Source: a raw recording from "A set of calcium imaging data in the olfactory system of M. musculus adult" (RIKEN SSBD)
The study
The authors use in vivo two-photon imaging of sensory neurons, their axon terminals in glomeruli, and mitral/tufted cells, to compare activity during nasal airflow (natural breathing, artificial sniffing or continuous flow) and during odors at several dilutions.

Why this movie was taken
It is one recording of many in that comparison. A living, tracheotomized adult mouse receives butyric acid 1:100 (inferred from the label) for 12 s under artificial sniffing, one cycle per 0.6 s (inferred). Mitral/tufted cells, probably their dendrites in glomeruli, express GCaMP3 (brighter when calcium rises). Stimulus times were not recorded; onset near 55 s is inferred from sampled trials of the series. Both panels show the same 370 x 24 µm strip. Top: fluorescence, gray. Bottom: blurred dF/F against the 48-53 s mean: black no change, red, yellow, white increasing rise, blue, cyan increasing fall. Frames are 0.102 s apart, each the mean of 3 scans, covering 48.0-75.8 s of 81 s. There is no motion or bleaching correction, so tissue shifts can mimic signal changes.

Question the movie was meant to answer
Does calcium signal in the strip change around the odor period or with the sniff cycle, and if so where, when and in which direction?

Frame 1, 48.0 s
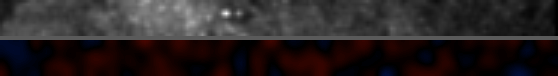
Mitral and tufted cells are the output neurons of the olfactory bulb. Each typically sends one apical dendrite into a glomerulus, where its tuft receives glutamate from the axons of sensory neurons that share an odorant receptor. Periglomerular and short-axon cells inhibit both the tufts and the incoming terminals, so an odor can raise or lower a glomerulus's output. Sensory neurons can also respond to airflow itself, and in other work mitral/tufted firing locks to the sniff cycle. Here the tracheotomy separates breathing from nasal flow, so the 0.6 s artificial sniff sets that rhythm, and butyric acid will probably arrive near 55 s. GCaMP3 reports the resulting calcium, but its slow decay will blunt each sniff's peak.

For now the cells appear to be at their pre-odor baseline. The brightest, finely textured zone is probably dense dendritic neuropil, perhaps one glomerulus, while the two compact bright spots beside it could be small processes or autofluorescent material. Resting brightness reflects expression and focus as well as calcium, so it does not identify the most active cells. Calcium departs only weakly from its mean, in scattered small rises and falls that follow no glomerular outline. Slight rises predominate, but one frame cannot separate sniff-driven activity from noise or tissue movement.

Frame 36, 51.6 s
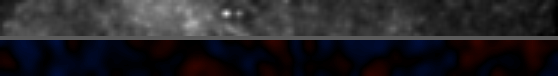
The mitral/tufted dendrites stay at their pre-odor baseline, with no sustained calcium rise or fall, yet their GCaMP3 signal already swings weakly with the artificial sniff. Over six cycles of about 0.6 s most regions crest and dip nearly together, so the slight rises at 48.0 s and the mostly weak falls now are two phases of one rhythm. The dim neuropil at the end nearest the brightest zone swings most, about 8% from trough to crest; the central neuropil swings about 6%, and the brightest zone much less.

Airflow alone could drive this. In other work, sensory neurons and mitral/tufted cells lock to sniffing without odor, at least partly through mechanosensation [PMC7378796]. The unequal size of the swing between regions is not what uniform brightening would give. But an almost simultaneous crest is also what a small airflow-locked change in focus would produce, and the two compact spots, which hold their places, cannot exclude that.

These seconds lie within the reference period, so slow deviations should average near zero; the rhythm survives because it is faster.

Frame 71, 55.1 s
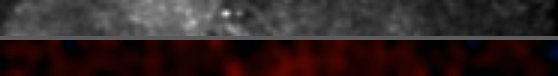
The mitral/tufted dendrites pass another crest of the weak sniff-locked rhythm, a shared rise along nearly the whole strip that is strongest in the neuropil just beyond the two compact spots, on the side away from the brightest zone. It peaks at 55.0 s at about 7% there and is already easing now. Similar crests came on the same beat, for example at 52.7, 53.2 and 54.4 s, each followed by a dip about 0.3 s later. This one is only slightly higher than the earlier ones in the central neuropil, so it is not yet an odor response.

If butyric acid arrives near 55 s, transduction, synaptic transmission and GCaMP3's rise leave little time for a signal. Known odor input is also usually glomerulus-specific, whereas a 370 µm strip probably crosses several glomeruli. Airflow-driven input or a small airflow-locked depth shift explains a shared, on-beat rise more simply.

The brightest zone is less regular: it was low through about 52.5-53.1 s while its neighbours crested at 52.7 s. A slower local change, in calcium or focus, must be added there. A rise that outlasts the next half sniff, or is confined to one patch, would mark the odor.

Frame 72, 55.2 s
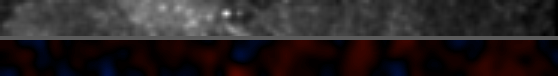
The shared rise across the mitral/tufted dendrites fades into weak, mixed rises and falls, as expected of the falling phase of a sniff-locked swing and not of the start of a sustained odor response. The central neuropil beyond the compact spots has dropped from about 7% at 55.0 s to about 2%, and the neuropil at the far end beyond the brightest zone is back at baseline.

Calcium could account for this. GCaMP3 releases calcium at roughly 5 per second at body temperature [PMC4630588], fast enough for a swing of a few percent to fall within one-third of a 0.6 s sniff, and earlier cycles fell at a similar pace. A small airflow-locked focus shift would look the same. The smaller compact spot also dims, with a local fall around it and a rise just beside it, so slight local movement or noise adds to the pattern there.

Butyric acid may not yet have reached the epithelium, or its signal may still be too small to see.

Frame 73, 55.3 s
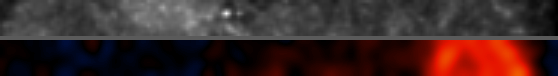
The mitral/tufted dendrites in one patch of neuropil now take up calcium abruptly, the first change that looks like an odor response. Within 0.1 s GCaMP3 signal there climbs to about 30%, several times any earlier swing, in a zone about 66 µm wide near the dim end away from the brightest zone, and fine processes emerge from the dark neuropil. Most other dendrites stay near baseline, with slight falls around the brightest zone and the extreme dim end.

A patch of this size switching on together fits synchronous glutamate release from sensory axons sharing a receptor, probably as butyric acid first arrives: mouse glomeruli have a median effective diameter near 78 µm [PMC12686850]. The weak airflow rhythm was shared along the strip and smallest here, and the compact spots hold position, so tissue movement is an unlikely cause.

The rise forms an arch around a somewhat weaker core, perhaps because the responding tufts are unevenly distributed. The core is about as dim at rest as the outer flank, so low resting fluorescence does not by itself explain the difference. Persistence beyond one sniff would strengthen the odor reading.

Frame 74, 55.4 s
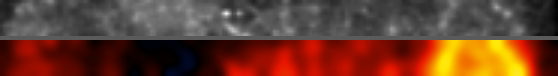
The mitral/tufted dendrites in the responding patch keep gaining calcium, so the event at 55.3 s was the start of a real rise and not a one-frame flicker. Within 0.1 s its dF/F roughly doubles, to about 65%, while its edges hardly move and its core stays slightly weaker. Growth in place, without spreading, fits continuing sensory input confined to one glomerulus, plus GCaMP3's lag behind calcium.

The central neuropil now also rises, to about 20%, in a patchy band between the compact spots and the hot patch, and the far end beyond the brightest zone reaches about 15%. The brightest zone stays near baseline with a slight local fall. The band could be neighbouring glomeruli with less sensitive receptors, or excitation spreading between glomeruli.

The curved process beside the compact spots brightens by about a third in this step, and the smaller spot brightens too, so a small depth shift could contribute. But the central rise is already about three times its largest airflow-locked crest, and the brightest zone between the rising regions does not move with them. Persistence will decide for the band, whereas the hot patch already looks odor-driven.

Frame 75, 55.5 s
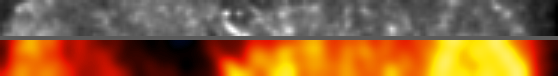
Butyric acid now seems to drive calcium into mitral/tufted dendrites at several sites, not just the first patch. The central neuropil, which I left undecided at 55.4 s, climbs steeply for a second step, and its fine processes brighten. The far end beyond the brightest zone rises too. Both follow the hot patch by about 0.1-0.2 s, well inside one sniff. Meanwhile the hot patch's weaker core largely fills in and its outer edge stays put.

This staggered order probably reflects glomeruli whose receptors bind butyric acid less strongly and so reach threshold later as odor builds up, though lateral excitation could also delay them. The brightest zone between the rising regions stays near baseline, which argues against uniform brightening. It may lack sensory input or be held down by inhibition, or its high resting fluorescence may hide a small rise. The curved process by the compact spots brightens and sharpens again, so a depth shift may still add to the signal there.

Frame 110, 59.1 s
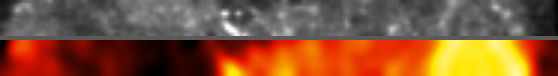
Butyric acid drives the mitral/tufted dendrites once per artificial sniff, in pulses that ride on a sustained rise. The hot patch crests every 0.6 s from 55.6 s and is now reaching its seventh crest; between crests it loses roughly a third of its signal. The central neuropil pulses at the same rate, about 0.1 s later, losing about half each time, and the far end beyond the brightest zone loses half to two-thirds. Each sniff therefore delivers a fresh burst of glutamate before GCaMP3 has cleared the last one.

The second sniff, near 56.2 s, is the strongest everywhere: about 115% in the hot patch, 95-100% in the central neuropil and 70% in the far end. Crests then shrink unevenly, to about 100%, 65-70% and 40%. Sensory-neuron adaptation or growing inhibition from periglomerular and short-axon cells probably trims the weaker inputs, while the most sensitive receptor keeps its glomerulus driven.

The brightest zone pulses too, reaching 23% on the second sniff and 11-19% on the others, so it is not silent. The curved process stays bright and pulses with its neighbours, which favors odor drive. Pulses several times larger than the pre-odor swing leave airflow-locked movement only a small part.

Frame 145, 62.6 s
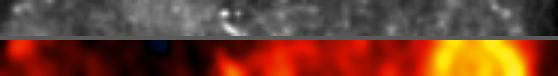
The mitral/tufted dendrites adapt while butyric acid keeps pulsing in with each sniff (12 s from about 55 s). The hot patch declines slowly and steadily, its crests falling from about 98% near 59.2 s to about 84% by 62.7 s and its troughs from about 60% to the mid-50s. The central neuropil drops mainly between the sniffs at 59.2 and 59.8 s and then holds crests near 50-60%. The far end beyond the brightest zone has stopped declining, with crests near 40%. Adaptation thus differs between regions and is not one fading signal.

Declining sensory-neuron output, transmitter depletion at their terminals or local inhibition could each explain this; calcium alone cannot choose. In GCaMP2 mice, habituation after a 30 s odor was mainly peripheral [PMC4585128]. Bleaching is unlikely to dominate, because the far end holds its level.

The hot patch's arch comes and goes within a sniff: its rim outruns the core as signal climbs, and the two are nearly equal as it falls. The rim roughly follows the bright fine processes flanking the core, suggesting that the most strongly driven tufts lie there. The curved process pulses and fades with its neighbours, as odor-driven dendrites would.

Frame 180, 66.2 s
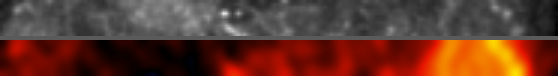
The mitral/tufted dendrites continue to follow each sniff of butyric acid while their response slowly adapts. From 62.7 to 65.8 s the hot patch's crests slip from about 84% to 75% and its troughs from the low 50s to about 45%, without a step. The central neuropil's crests ease from about 55% to 43-50%, and those of the far end beyond the brightest zone from about 42% to 36-37%. The present moment is just after a sniff trough, so the weak signal here reflects sniff phase more than a fall in drive, and the hot patch is already climbing again.

The hot patch keeps its outline throughout, and its outer flank, beside the bright fine processes, holds the most signal in the trough. This uneven residue probably means that the most strongly driven tufts carry the most calcium from one pulse to the next.

A gradual, slightly different decline in each region suggests sensory-neuron adaptation with some local inhibition. The brightest zone keeps pulsing by only about 10%. Because the patch never approaches baseline between pulses, its input has not ended.

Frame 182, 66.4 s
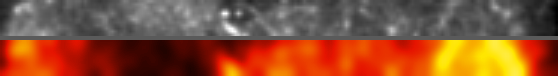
The mitral/tufted dendrites take up calcium again as one more sniff delivers a fresh pulse of butyric acid on top of the adapted response; this is the nineteenth such pulse since 55.3 s. The hot patch rises first: by 66.3 s its signal jumps from about 55% to 72% within an unchanged outline, strongest along the rim, and it then nearly levels off. The central neuropil and the far end beyond the brightest zone rise only slightly at first, then strongly, to about 38%, by 66.4 s. The stagger of about 0.1 s is the one seen at odor onset and on every sniff since. It is expected if the most sensitive receptors drive their glomerulus first as odor builds up within a sniff; in other work, onset latencies spread over about 150 ms between glomeruli [PMC6397951]. Lateral excitation could also delay the others.

The later rise is broad, even the brightest zone lifts faintly, and it comes at nearly the same sniff phase as the weak pre-odor swing, so airflow-locked movement may add a few percent. It cannot supply most of a rise several times larger.

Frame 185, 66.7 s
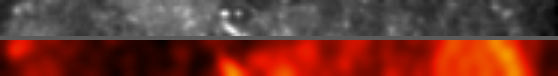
The mitral/tufted dendrites now lose calcium over about half a sniff, completing the rise and fall of one sniff-driven pulse of butyric acid. The hot patch falls first, dimming by 66.5 s from its core and the flank facing the central neuropil, while the outer flank stays strongest. The neuropil beside the compact spots still climbs at 66.5 s and only then declines, so its lag appears in the peak as well as the rise. By 66.7 s the far end has lost more than half of its rise and keeps it best at its extreme edge.

The likely cause is less glutamate from sensory axons between inhalations, probably with local inhibition; GCaMP3 lag smooths the fall. A loss of roughly half in 0.2-0.3 s is within the indicator's reach, given its calcium release rate near 5 per second at body temperature [PMC4630588], so movement is not needed to explain it. The compact spots hold position.

The hot patch reaches about 40%, slightly below the preceding troughs, which continues the slow adaptation. With odor offset inferred near 67 s, the next pulses will show whether butyric acid is still arriving.

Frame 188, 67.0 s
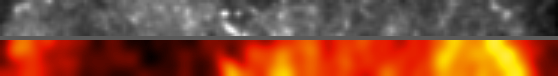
The mitral/tufted dendrites take up calcium again, on schedule with the artificial sniff. The hot patch begins to rise at 66.8 s and jumps by 66.9 s, mainly along its rim, about 0.6 s after its jump at 66.3 s. This is the twentieth pulse in an unbroken train since 55.3 s, which establishes that the odor response is locked to the sniff; butyric acid is still reaching the epithelium.

The stagger recurs too. At 66.8 s the central neuropil and far end are still losing calcium while the hot patch gains; they recover little by 66.9 s, then rise sharply at 67.0 s as the patch levels off. Opposite directions at one moment rule out uniform brightening and fit either glomeruli with different sensitivities or delayed lateral excitation.

The crest is slightly weaker than before, about 69% in the hot patch and 30% in the far end against 76% and 38% one sniff earlier. Ongoing adaptation would do this, as would less odor in this sniff. The late, broad rise may contain a few percent of airflow-locked movement, about the size of the pre-odor swing.

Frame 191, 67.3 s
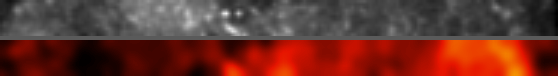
The mitral/tufted dendrites lose calcium for about half a sniff, the falling phase of the twentieth butyric acid pulse. The hot patch again leads the decline: its core and the flank facing the central neuropil dim by 67.1 s, when the neuropil beside the compact spots has barely changed. That neuropil then fades from 67.2 s. The hot patch keeps its outline and stays the strongest site, at about 40% and especially on its outer flank, so the cells there probably hold calcium between pulses of glutamate from the sensory axons.

The far end beyond the brightest zone falls from about 29% to 10% in 0.3 s, a little below its earlier troughs. That pace is similar to its earlier cycles and is possible for GCaMP3, whose calcium release rate is near 5 per second at body temperature [PMC4630588]. It therefore implies that glutamate release there nearly stops between sniffs, and does not require depth movement.

Odor offset cannot yet be told from a sniff trough. A missing or smaller rise near 67.4-67.6 s would suggest butyric acid has stopped.

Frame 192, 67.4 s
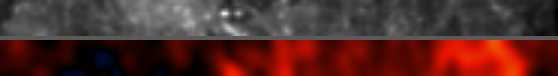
The mitral/tufted dendrites lose more calcium almost everywhere and, for the first time in twenty cycles, no rise begins on schedule. The hot patch drops from about 40% to 29%, the largest fall in absolute terms but the smallest in proportion; the central neuropil loses more than a third of its remaining signal, leaving islands of weak rise, and the far end beyond the brightest zone loses half and slips slightly below baseline in places. The hot patch keeps a clear rim.

This fits glutamate release having stopped while the most strongly driven tufts retain the most calcium. At the matching points of the last two sniffs, 66.2 and 66.8 s, the hot patch was already climbing by about 10%. Its continued fall could mean that butyric acid has stopped, but a delay of one frame would look the same, so 67.5-67.6 s matters more.

Clearing of residual calcium should not by itself carry the far end below baseline, but the dips there are patchy and no larger than the pre-odor swing, so they may be noise or the low phase of the airflow rhythm.

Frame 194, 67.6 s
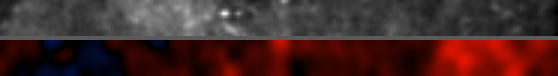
The mitral/tufted dendrites miss the expected twenty-first pulse, so butyric acid has stopped reaching the sensory neurons. After twenty crests 0.6 s apart, spanning the 12 s exposure, the hot patch's next rise was due near 67.5 s; instead it falls to about 24% by then, especially along its inner flank, and to about 21% by 67.6 s, when its rim no longer exceeds its core. The central neuropil is down to about 10% and lacks the rebound due near 67.6 s. This agrees with the inferred offset near 67 s.

The hot patch remains raised because calcium clearance and GCaMP3 decay take time; its signal has been halving about every 0.3 s since the last crest, as it would without fresh glutamate. The far end dips below baseline over a wider area, perhaps the start of post-odor inhibition.

A process at the central neuropil's edge begins to brighten as its surroundings fade. The same process does so after the odor in other trials of this series, so it may be a late dendritic response; a repeatable small shift at the border of the imaged strip could mimic one.

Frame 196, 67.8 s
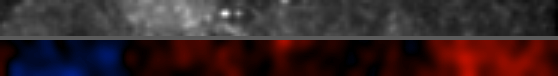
The mitral/tufted dendrites continue to lose calcium without a delayed pulse, which confirms that butyric acid has stopped. A sniff response due near 67.5 s is still absent by 67.8 s, too late for the one-frame delay I allowed. The hot patch fades slowly, to about 16%, and its peaks even out within the same outline, as expected of residual calcium and GCaMP3 decaying without fresh glutamate release. The central neuropil thins to islands near baseline.

The far end instead sinks further below baseline, to about -6%, and its scattered dips merge into a zone roughly 75 µm wide that stops at the border of the brightest zone, where a faint rise remains. That glomerulus-like extent, lasting several frames, makes post-odor inhibition or loss of resting, airflow-driven input plausible. The same zone sinks after odor in other trials of this series, so it is not a chance fluctuation. The fall is still weak, however, and an odor-linked depth shift that repeats between trials could contribute. Persistence through the next sniffs would help.

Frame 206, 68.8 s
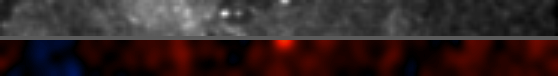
The mitral/tufted dendrites of the hot patch clear their remaining calcium with no odor-sized pulse at either sniff due near 68.1 and 68.7 s, so butyric acid no longer drives them. The outer flank, strongest during odor, fades ahead of the core. A small focus within the patch persists until about 68.5 s, and by 68.8 s only about 5% remains. A decline over about a second fits residual calcium plus GCaMP3 decay.

The far end stays below baseline, sinking to about -10% at 68.1-68.3 and 68.6 s and easing between. The weak swing with each sniff seen before odor is therefore still present, and the partial recovery at 68.8 s, when the strip brightens slightly almost everywhere, is probably its rising phase. Averaged over a sniff the far end remains about 6-8% low, which fits lingering inhibition or reduced airflow-driven input; a lasting focus change is also possible.

The process at the central neuropil's edge stays about 20% above baseline while its surroundings near baseline, so a few dendrites may clear calcium slowly or fire late, unless a repeatable tissue shift explains it. The band in the brightest zone rises with the rest of that zone and is not a separate response.

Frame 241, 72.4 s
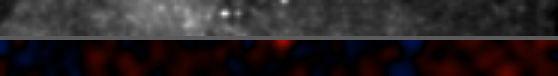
The mitral/tufted dendrites return close to their pre-odor baseline, as expected once butyric acid has stopped and residual calcium is cleared. The hot patch loses its last clear excess by about 69.3 s and then stays within a few percent of baseline. A weak swing continues along the strip with each 0.6 s sniff, about as large as before odor, so airflow-locked modulation, or airflow-locked movement, did not need the odor.

The far end beyond the brightest zone swings between about -8% and baseline on every sniff, while its sniff average stays some 3-6% low. Its apparent recoveries, for instance at 70.0 and 71.2 s, are crests of that rhythm and not the end of the fall. Lingering inhibition, lost airflow-driven input, depth drift or bleaching could explain the low average.

The process at the central neuropil's edge fades gradually, from above 20% to about 10%, while its neighbours hover near baseline. Slow calcium clearance in one process is possible; tissue easing back is the alternative. The brightest zone as a whole fluctuates by several percent, so its band is not a clear response.

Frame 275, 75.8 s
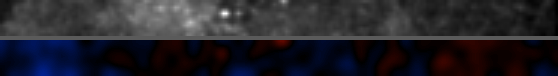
The mitral/tufted dendrites stay near pre-odor baseline, with no new odor-like response about 8 s after butyric acid stopped. What continues is the weak swing with each artificial sniff. In the hot patch it runs between about 0 and 7%, so the faint rise that looks fuller at 73.0 s, nearly gone at 75.2 s and back by 75.8 s is one rhythm sampled at different phases. Its average, about 3-4%, is slightly above that of the preceding seconds. Residual calcium should only decline, so airflow-driven or spontaneous input, or slow focus drift over dim neuropil, probably contributes.

The far end beyond the brightest zone swings between about -8% and just above baseline, and its sniff average stays about 4% low. The late level differs between trials of this series, so drift or bleaching could account for it, whereas the deeper fall just after odor is the part that repeats.

The process at the central neuropil's edge is now only about 5-7% above baseline.

Sniff-locked modulation without odor therefore persists to the end, but it is an order of magnitude smaller than the odor pulses, and this signal alone cannot separate airflow-driven calcium from airflow-locked movement.

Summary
Sensory neurons that share an odorant receptor excite mitral/tufted dendrites within a glomerulus, while local interneurons limit the output. From 48.0 to 55.2 s the dendrites showed only a weak swing of a few percent with each 0.6 s artificial sniff. At 55.3 s calcium rose abruptly in one 66 µm patch, probably a glomerulus, as butyric acid arrived, and the central neuropil and far end followed about 0.1 s later. Twenty pulses then came, one per sniff, on top of a sustained rise. The second, near 56.2 s, was the strongest: about 115% in the hot patch, 95-100% in the central neuropil and 70% in the far end. The far end fell to crests near 40% within a few sniffs and held there, the central neuropil settled near 50-60% by 60 s, and the hot patch declined steadily to about 69% at the last crest, 66.9 s. Sensory adaptation or local inhibition could explain this. The pulse due near 67.5 s was missing, so odor input had stopped; the hot patch then halved about every 0.3 s and was near baseline by about 69.3 s. The far end sank to about -10% near 68.2 s and stayed some 4% low. The weak sniff rhythm continued to 75.8 s.

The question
Yes for the odor. Calcium signal rises during the odor period in the hot patch (absent at 48.0 s, strong at 55.4 s), the central neuropil and the far end, and only by about 10-20% at crests in the brightest zone. Yes also for the sniff cycle: all twenty sniffs of the odor period produce a pulse, and the same train appears in three further trials of this odor. Without odor a sniff-locked swing exists too, largest in the far end (about 8% trough to crest) and smallest in the hot patch and brightest zone (about 3%), but focus movement with airflow could cause it. Downward change is limited to the far end after odor: its early fall repeats between trials, while its later level varies. Odor timing is inferred and there is no sniff trace.

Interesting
1. The hot patch leads the other regions by about 0.1 s on every one of the twenty sniffs. The order is secure; the cause is not. In other work, glomeruli with more sensitive receptors are thought to respond earlier in a sniff [PMC12236928], but excitation may also spread laterally. Several dilutions and sensory-terminal imaging would test this.

2. The hot patch responds somewhat more along its rim than its core as each pulse climbs, and the difference shrinks as it falls. Responsive tufts or sensory input may be unevenly distributed. The core is about as dim at rest as the outer flank, so dim resting fluorescence is not the whole explanation. Z-stacks and sparse labelling would help.

3. The weak swing without odor differs in size between regions, in a pattern that repeats between trials. That fits region-specific airflow input, though nearly simultaneous crests also fit movement. A static red marker, stopped airflow and continuous flow would separate them.

4. The far end rises with odor, then falls below baseline from about 67.7 s. This could be post-odor inhibition or loss of airflow-driven input. Confidence is moderate that it is real and low about its cause. Blank-air trials, motion correction and local GABA receptor block would test it.

